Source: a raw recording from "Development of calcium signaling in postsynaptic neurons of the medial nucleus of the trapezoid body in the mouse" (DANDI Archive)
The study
The medial nucleus of the trapezoid body (MNTB) is an auditory brainstem relay whose glycinergic neurons are each driven by a giant glutamatergic synapse, the calyx of Held. The authors imaged calcium in slices from mice aged one day to three weeks, spanning hearing onset (about day 12), while giving transmitter receptor agonists or trains of electrical stimuli, to ask how calcium signalling changes with age.

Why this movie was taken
It is one recording of many, not chosen for what it shows. A slice from a male mouse, postnatal day 14, received electrical stimulation at 50 and 100 Hz; stimulus times and order are not stored. Widefield GCaMP fluorescence brightens as calcium rises. Left: fluorescence at fixed contrast, not corrected for bleaching. Right: dF/F against each pixel's running 40 s median after removing a linear trend, smoothed 1.5 px; black -1.3%, dark grey no change, white +3.9%. This hides slow changes. Paired light and dark edges suggest tissue movement; horizontal bands or uniform shifts may be optical. No motion correction. Every second raw frame is shown (about 2 s apart, 0 to 178.5 s), binned 4x4. Scale not recorded; orientation may be rotated or mirrored.

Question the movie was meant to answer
Does fluorescence in MNTB neurons change during 50 and 100 Hz stimulation at this age, and if so where, when and by how much?

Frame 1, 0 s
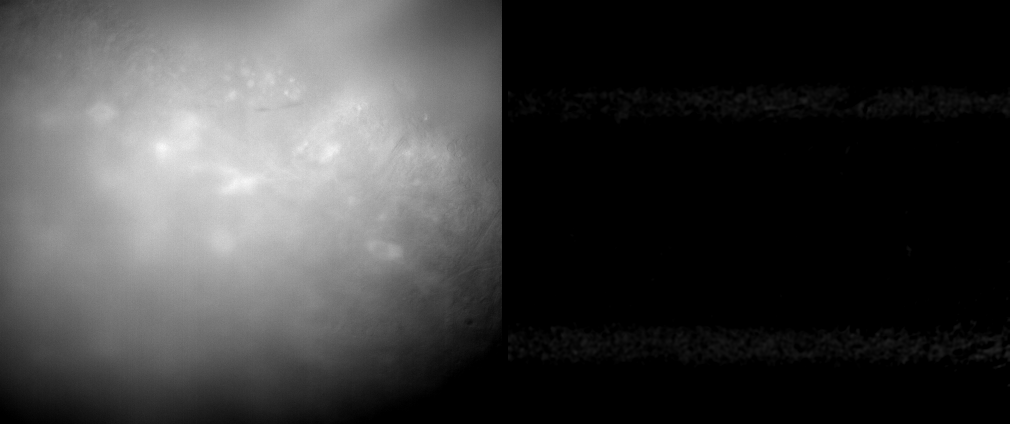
The MNTB principal neurons in this slice are glycinergic relay cells, each driven at its soma by one calyx of Held. Known from other work, calyceal glutamate opens fast AMPA receptors and, more so in younger animals, NMDA receptors. The resulting spikes open voltage-gated calcium channels, while buffers, pumps and mitochondria clear the calcium that enters. By postnatal day 14, just after hearing onset, NMDA currents are shrinking and strong potassium currents keep spikes brief, so each spike probably admits less calcium than in a neonate. Trains at 50 and 100 Hz ask whether entry still outpaces clearance enough to brighten GCaMP.

Several compact bright bodies, probably GCaMP-expressing somata, stand out of a broad haze of neuropil and out-of-focus cells. One isolated oval has a dimmer centre, as expected if the indicator is excluded from the nucleus. Brightness alone cannot separate high resting calcium from strong expression or poor health, and the cluster of small beads may be damaged tissue.

No neuron shows its own calcium rise yet: dF/F is low almost everywhere, and its straight bands cross cells and neuropil alike, so they are probably optical. The cells' activity is therefore undetermined at this moment, and one frame cannot establish a resting baseline.

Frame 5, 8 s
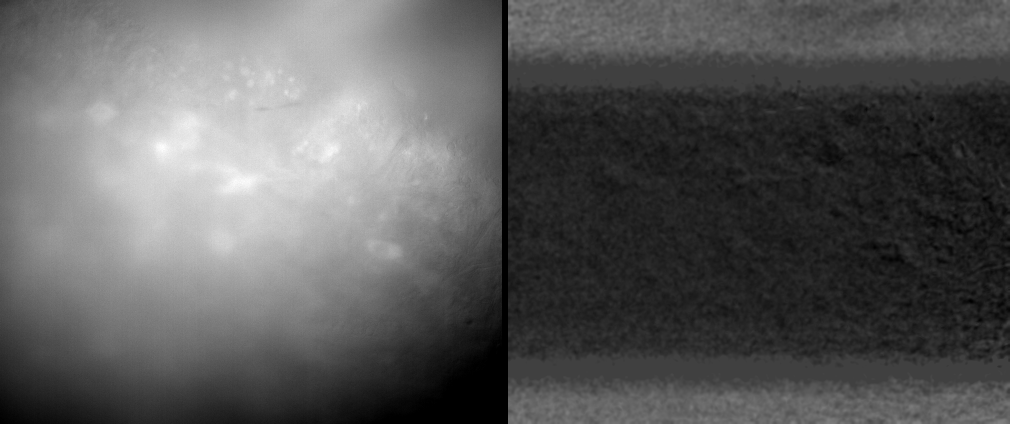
No MNTB neuron shows a calcium rise of its own over these eight seconds. dF/F stays low through 6 s and then lifts across the whole field at 8 s, but it does so in straight bands that cross somata, neuropil and nearly cell-free margins alike. Calyx-driven entry should instead brighten individual somata, each within its own outline, so this step is probably a change in illumination or detection. The raw somata keep their shape and relative brightness.

At 8 s, the soma cluster and the isolated oval cell look slightly darker than their surroundings in dF/F, and fine light-dark edges run through the fibrous tissue around them. Slight movement or a focus shift explains this better than falling calcium.

The neurons may not have been stimulated yet, or their spikes may admit too little calcium to detect. With frames 2 s apart, a brief transient could also have been missed, so this silence does not show that the synapses are failing.

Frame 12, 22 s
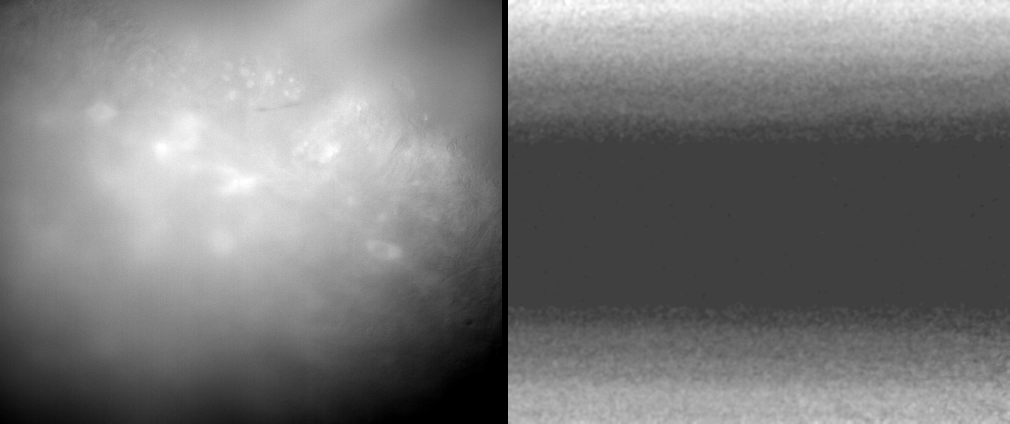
The MNTB neurons still show no calcium response of their own. The somata keep their outlines and relative brightness, and none stands out in dF/F from its neighbouring neuropil. The large swings are shared: both margins of the field fall sharply at 18 s and are bright again by 22 s, in straight bands that ignore cell boundaries and include nearly cell-free areas. Calcium entering through spike-opened channels would not follow such bands, so fluctuating illumination or detection remains the better explanation.

The fine paired edges in the fibrous tissue and around the bead cluster persist at 10 s and largely fade by 12 s, as do the darker patches over the somata. This supports the earlier reading of a brief movement or focus shift.

The even mid-field at 20 and 22 s probably reflects pixels sitting at their own running median, so it is not independent proof of silence. Either no train has arrived, or entry is too small or brief to detect here.

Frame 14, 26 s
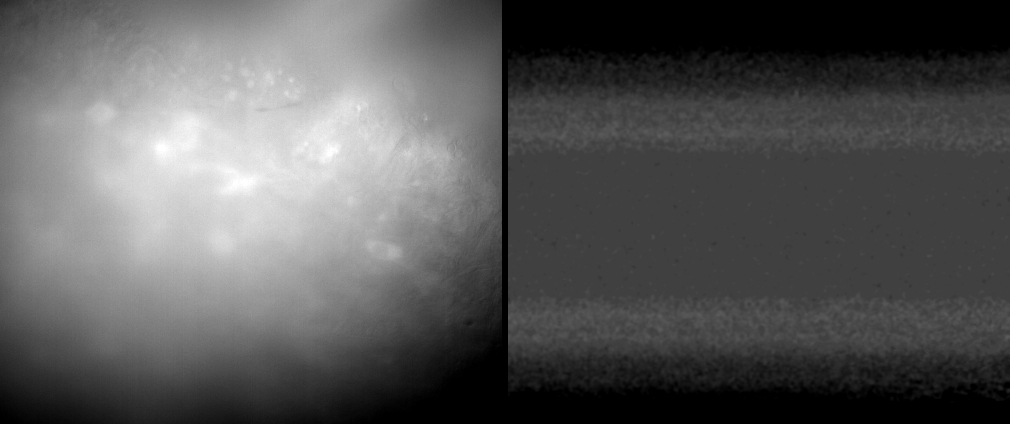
The MNTB neurons remain without a detectable calcium response through 26 s. The brightest somata, including the isolated oval cell, keep their shape and relative brightness in the raw fluorescence, and none separates from adjacent neuropil in dF/F. The margins stay raised at 24 s, then fall below baseline by 26 s. This drop spans cells and nearly cell-free tissue in the same straight bands, so it is probably another optical fluctuation rather than calcium being pumped out after a train.

Most of the bright somata lie in the even middle zone, where pixels sit close to their running median. A calcium rise well above the shared fluctuation should still lift a soma out of that zone, so a large, lasting response at these sampled moments is unlikely, whereas a small or brief one remains possible. No paired edges reappear, suggesting the slice is holding still. Whether a train has been delivered remains unknown.

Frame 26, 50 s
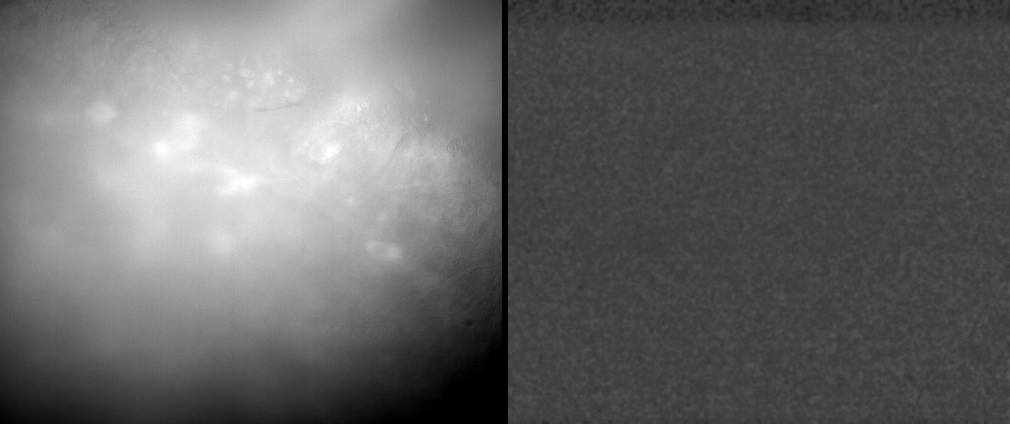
One deep MNTB neuron probably raised its calcium briefly near 46 s, the first credible response here. A compact, soma-sized round patch brightens in the hazy tissue beside the blurred round body in the lower middle of the nucleus. It is already faint at 44 s, peaks at roughly 0.4% over its surroundings at 46 s and is gone by 48 s. Its smooth round shape, unlike the straight bands, fits an out-of-focus cell whose signal is diluted by the haze above it. The patch stands well above the local noise and the tissue shifts very little across these samples, so movement does not explain it.

Calcium probably entered during a spike burst and was cleared within seconds. Because each principal neuron usually has a single calyx, stimulating one axon could activate one cell alone, though spontaneous firing is equally possible and nothing here times the trains.

The other somata, including the isolated oval cell, keep their relative brightness and show no separate rise. The margins swing up at 38 s, down at 42 s, then nearly level by 46 to 50 s, across cells and sparse tissue alike, so these changes remain probably optical.

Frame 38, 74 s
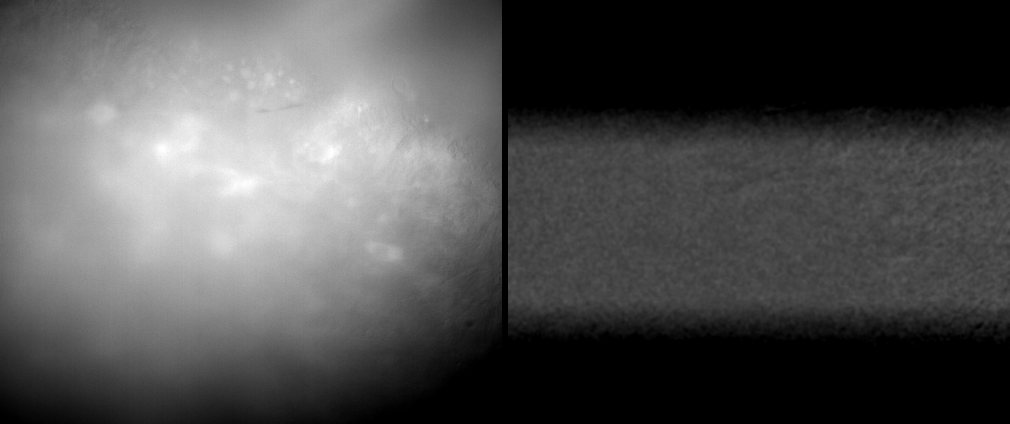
One MNTB cell, or a small out-of-focus group, probably raised its calcium between 64 and 68 s. A diffuse, rounded patch at the edge of the speckled bright cluster is absent at 62 s, appears at 64 s, peaks near 0.4% at 66 s, is nearly gone at 68 s and has vanished by 70 s. It stays in place while the slice moves only slightly, is about as wide as the isolated oval soma is long, and lacks a paired dark edge, which fits light scattered from a deeper cell better than tissue shift. It lies far from the 46 s site, so it is a different cell. A spike burst probably opened calcium channels and clearance followed within seconds; a train that recruited few calyceal axons or spontaneous firing could cause it, and its timing alone cannot decide.

A weaker, single-sample patch of about 0.2 to 0.3% appears at 52 s over the soma next to the brightest soma. It is gone by 54 s, so it remains doubtful.

The other somata show no separate rise. Paired edges around the beads, thin fibre and fibrous tissue strengthen by 70 s, indicating slight movement. The steep fall across both margins at 74 s ignores cell boundaries and is probably optical; it hides modest responses there.

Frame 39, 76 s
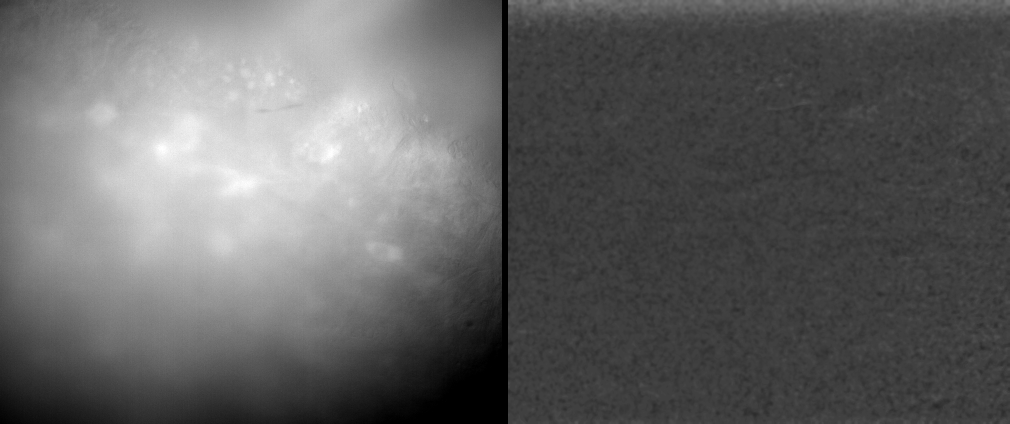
The MNTB neurons show no calcium response of their own at 76 s. With the field nearly level, the margins hidden at 74 s can be read again, apart from a narrow raised strip along one edge, and no soma there or in the middle stands out. The margins recovered within one 2 s sample, across somata, neuropil and sparse tissue together. Calcium entry and clearance should vary from cell to cell, so this quick shared return supports an optical cause for the 74 s fall.

Very faint brightening touches the beads, the thin fibre and part of the speckled cluster. Because the fibre, a dark structure in the raw fluorescence, changes along with them, slight movement or refocusing is likelier than calcium. It therefore does not count as a repeat of the 66 s candidate, which remains a single unconfirmed event. The isolated oval cell is unchanged. A small or brief response could still have been missed.

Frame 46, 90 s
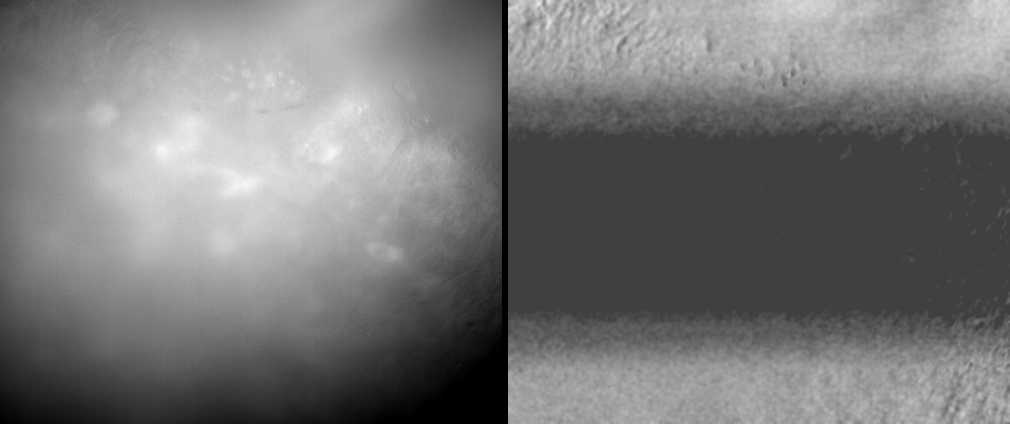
No MNTB neuron shows a convincing calcium rise between 76 and 90 s. The best test comes at 78 and 80 s, when the field is nearly level and ordinary pixel noise is visible, yet no soma separates from its neuropil. From 84 s both margins rise, plunge by 86 s, partly recover by 88 s and are strongly raised at 90 s. Somata, fibrous tissue and sparse tissue swing together, so fluctuating illumination or detection remains likelier than calcium entering and being cleared.

Thin slivers brighten at 88 and 90 s beside the brightest soma of the speckled cluster, but similar ones appear through the fibrous tissue, and paired edges return around the beads. Slight movement explains these better than a repeat of the 66 s candidate.

The middle zone at 90 s lacks even noise, because its pixels equal their running median, so modest responses there could be hidden. Whether a train reached these calyces remains unknown.

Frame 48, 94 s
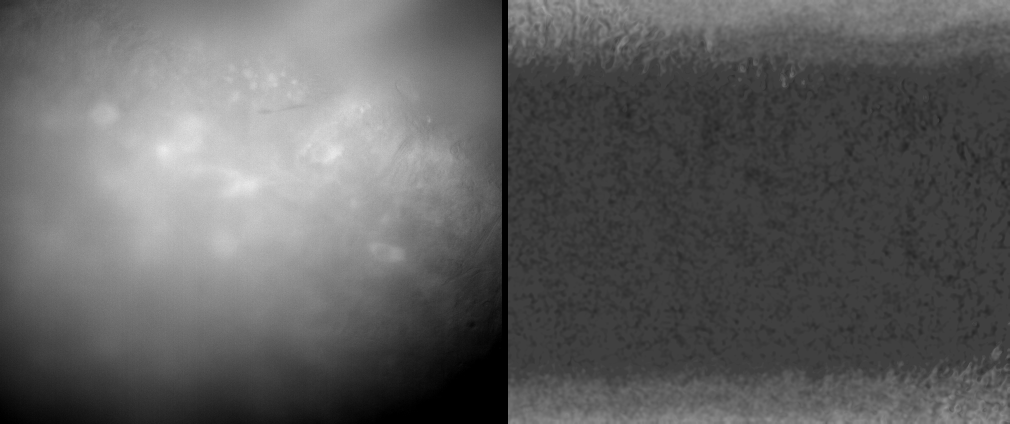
The MNTB neurons again show no calcium rise of their own between 90 and 94 s, and the main change is shared by the whole tissue. Raw fluorescence falls by a few percent across fibrous tissue, somata and nearly cell-free areas together, while the slice begins to slide sideways. Calcium clearance should differ from cell to cell, so this common loss is probably optical or mechanical. In dF/F it shows mainly as shrinking margins, because the middle zone sits at its own running median and hides the fall there.

That middle zone, flat at 90 and 92 s, regains fine speckle at 94 s. No bright soma-shaped patch stands out against it: the isolated oval cell, the other bright somata and the sites of the 46 and 66 s candidates all blend into their surroundings. This argues against a large response at that moment, though a small or brief one could be missed.

The paired light and dark edges at 92 s along the beads, the thin fibre and the upper edge of the speckled cluster fit the same sliding, which shifts each structure by a small fraction of a soma's width. Neither candidate response has repeated.

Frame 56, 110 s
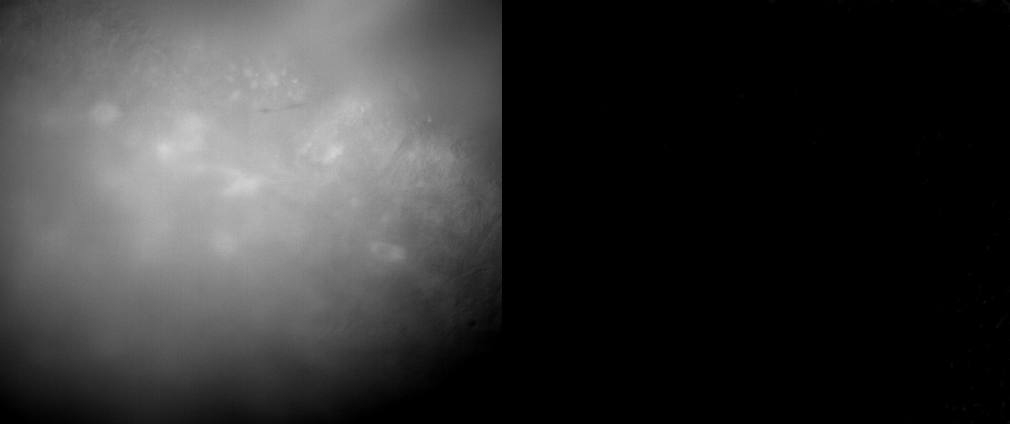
The MNTB neurons still show no calcium rise of their own, and the dimming that deepens through 110 s is unlikely to be a fall in calcium. Raw fluorescence keeps falling by several percent from 94 s, in somata, fibres and sparse tissue together, while the slice slides further sideways, by about a tenth of the isolated oval cell's length at 102 s. The nearly level dF/F from 100 to 104 s therefore reflects a baseline that has fallen with the tissue, not steady fluorescence. Even so, a cell that brightened against its neighbours would still stand out, and neither the oval cell, the other bright somata nor the two earlier candidate sites do.

By 108 s the loss shows in dF/F, and at 110 s almost every pixel lies at or below -1.3%. Unlike the earlier swings, this drop includes the middle zone, yet the cells keep their outlines and nearly their relative brightness. Reduced illumination or detection, with displacement or a focus change, is likelier than synchronized calcium clearance. Paired edges around the beads and somata at 108 s fit that movement.

A modest calcium rise at 110 s could be hidden beneath this dimming in dF/F.

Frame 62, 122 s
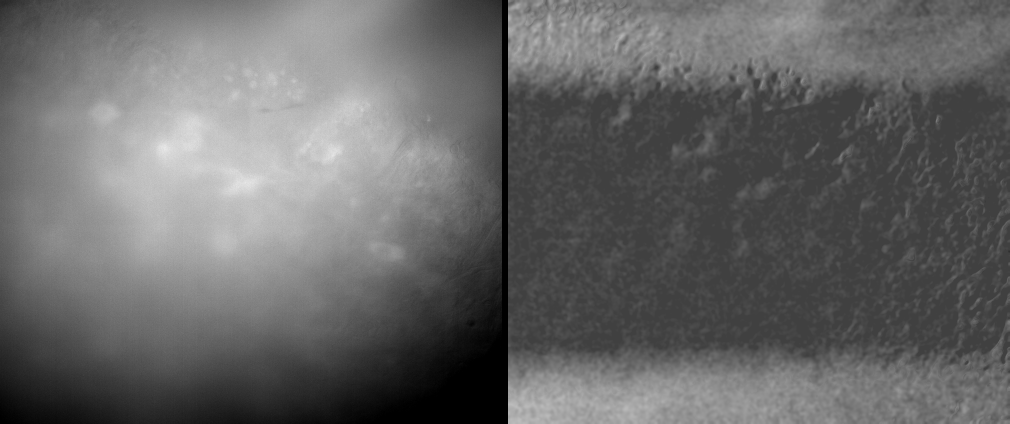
Several MNTB somata may carry slightly more calcium at 122 s, but movement explains their brightening at least as well. As the field recovers, faint soft patches appear beside the brightest somata, the rounded cell at the edge of the nucleus and the blurred round body in the lower middle. A train driving several calyces could raise calcium in these cells together. However, the patches tend to lie toward the same side of each bright body, and the beads and fibrous tissue show strong light-dark edges, as expected if the slice shifted or refocused. The isolated oval cell shows no clear rise.

The dimming persists through 120 s, with only a slight lift at 112 s, then reverses within one sample across cells and sparse tissue alike. So synchronized a return supports the optical reading of the drop. Calcium during those roughly ten seconds cannot be judged from dF/F, though no soma visibly brightens relative to its neighbours in the raw fluorescence. A modest response to a train could have been missed.

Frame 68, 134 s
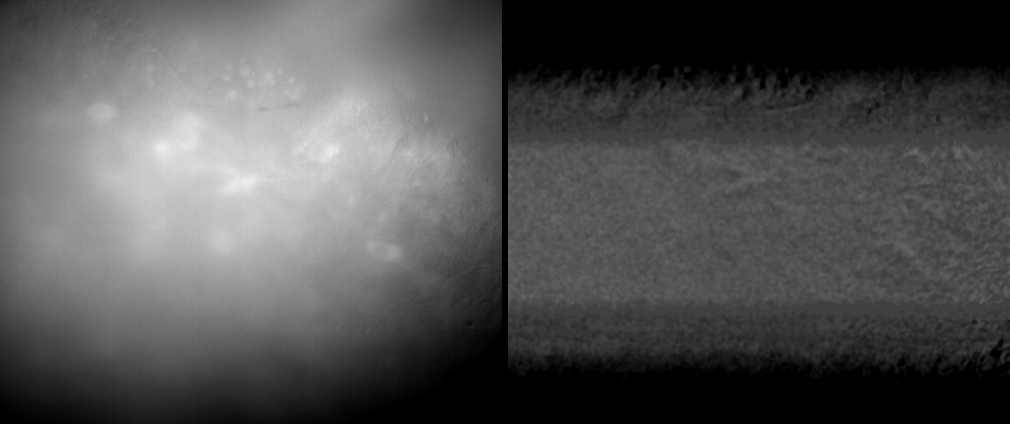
Two separate MNTB sites probably raised their calcium together near 124 s, and both lie at or near earlier candidates. A soft, soma-sized patch brightens by about 0.4% in the hazy tissue beside the blurred round body, within about half a soma's width of the 46 s site, and lasts through 126 s before fading by 128 s. The patch at the edge of the speckled cluster, active near 66 s, is also raised by about 0.2 to 0.3% at 124 s and has dropped by 126 s. Near-simultaneous rises in distant cells suggest a shared cause, such as a train recruiting both calyces, although chance spontaneous bursts cannot be ruled out from one coincidence.

The slice is sliding back toward its earlier position at the same time, and many somatic edges at 122 and 128 s follow that movement. These two patches differ: they are rounded, rise and fall while the tissue shifts smoothly, and survive when that shift is allowed for. The darker dF/F at the deep site at 128 s is not a fall below its earlier level, since raw fluorescence there only returns close to its value before the rise; a shifting running median probably explains it.

At 134 s the margins plunge while the middle rises slightly, across cells and sparse tissue alike, so this is probably optical. The isolated oval cell shows no separate rise.

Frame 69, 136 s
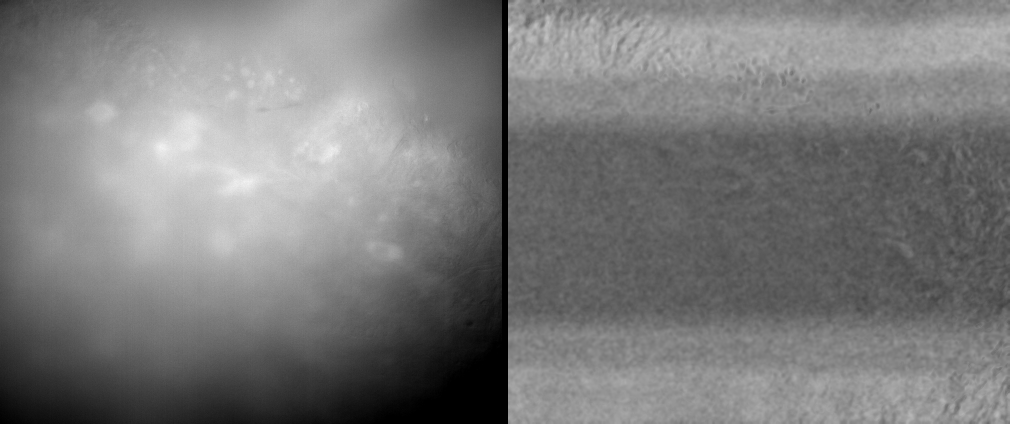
The MNTB neurons show no calcium rise of their own at 136 s. Both margins swing from far below baseline to clearly above it within one 2 s sample, carrying fibrous tissue, beads and sparse tissue with them in straight bands, while the middle zone barely changes. Calcium entry driven by individual calyces should brighten separate somata, so this reversal is probably optical, like the fall at 134 s.

The middle zone, where most bright somata lie, shows ordinary fine speckle, so a strong response should be visible there. Neither the bright somata nor the 46, 66 and 124 s candidate sites separate from their neuropil. A thin, faint bright sliver lies along one side of the isolated oval cell, but a similar one was present at 134 s and the nearby fibrous tissue has matching edges. Slight movement explains it better than calcium filling the soma. A small or brief response could still be missed.

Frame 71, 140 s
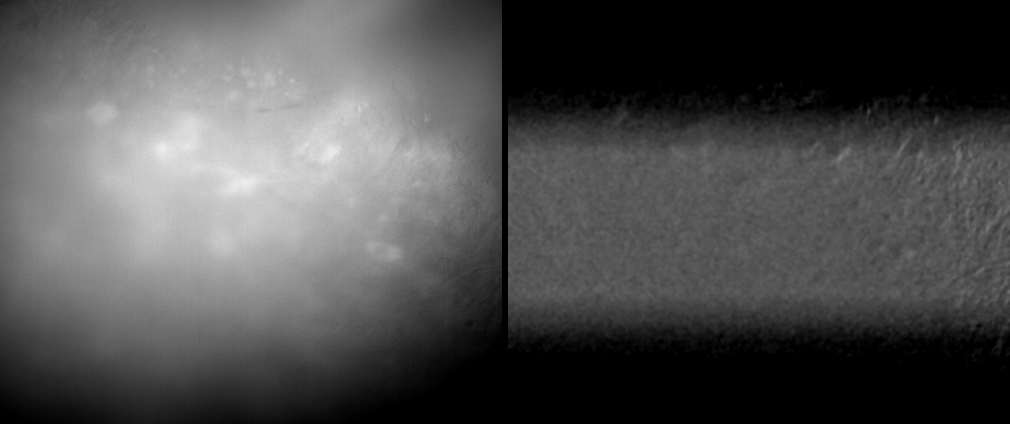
The MNTB neurons show no convincing calcium rise of their own between 136 and 140 s. The middle zone keeps its ordinary fine speckle throughout, so a large response in the bright somata there should show, yet none separates from its neuropil, and neither do the 46, 66 and 124 s candidate sites.

The bright sliver on the isolated oval cell shrinks to a small spot by 138 s and has almost gone by 140 s. It never fills the soma, and the thin fibre and fibrous tissue show matching light-dark edges, so slight movement remains likelier than calcium entering and being cleared.

The margins stay raised at 138 s, then plunge beyond -1.3% by 140 s across beads, fibrous tissue and sparse tissue together. Pumps and buffers in separate cells would not act in such unison, so this is probably optical. A faint patch can still be seen by the rounded cell at the nucleus edge, but once slight movement is allowed for, that cell is no brighter against its surroundings. Responses farther out in the margins at 140 s could be hidden.

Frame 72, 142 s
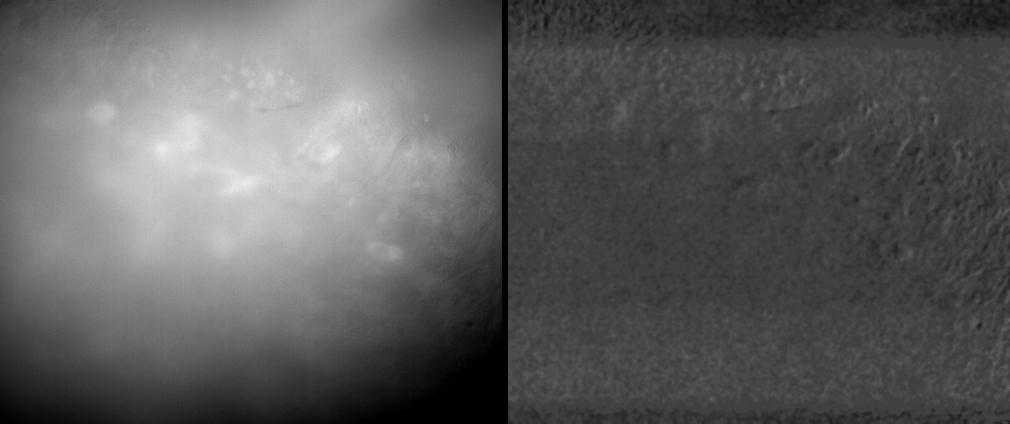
No MNTB neuron shows a convincing calcium rise of its own at 142 s. A faint soft patch brightens over or just beside the rounded cell at the nucleus edge, and another lies beside the bright soma cluster nearby, but once the small movement of the slice is allowed for, neither cell gains more than about 0.1% against its surroundings.

Calyx-driven spiking could raise calcium in both places, but the brightest soma and the elongated bright body below it carry small dark patches at the same moment. The beads, thin fibre and fibrous tissue also show light-dark edges, as does the isolated oval cell. The tissue has shifted by a small fraction of a soma's width since 134 s, so slight movement or refocusing explains this mixture better than calcium entry in some cells and clearance in others.

Most of the margins recover within 2 s while the middle zone dims slightly, across somata and sparse tissue together, so these changes are probably optical. The 46, 66 and 124 s candidates do not clearly repeat.

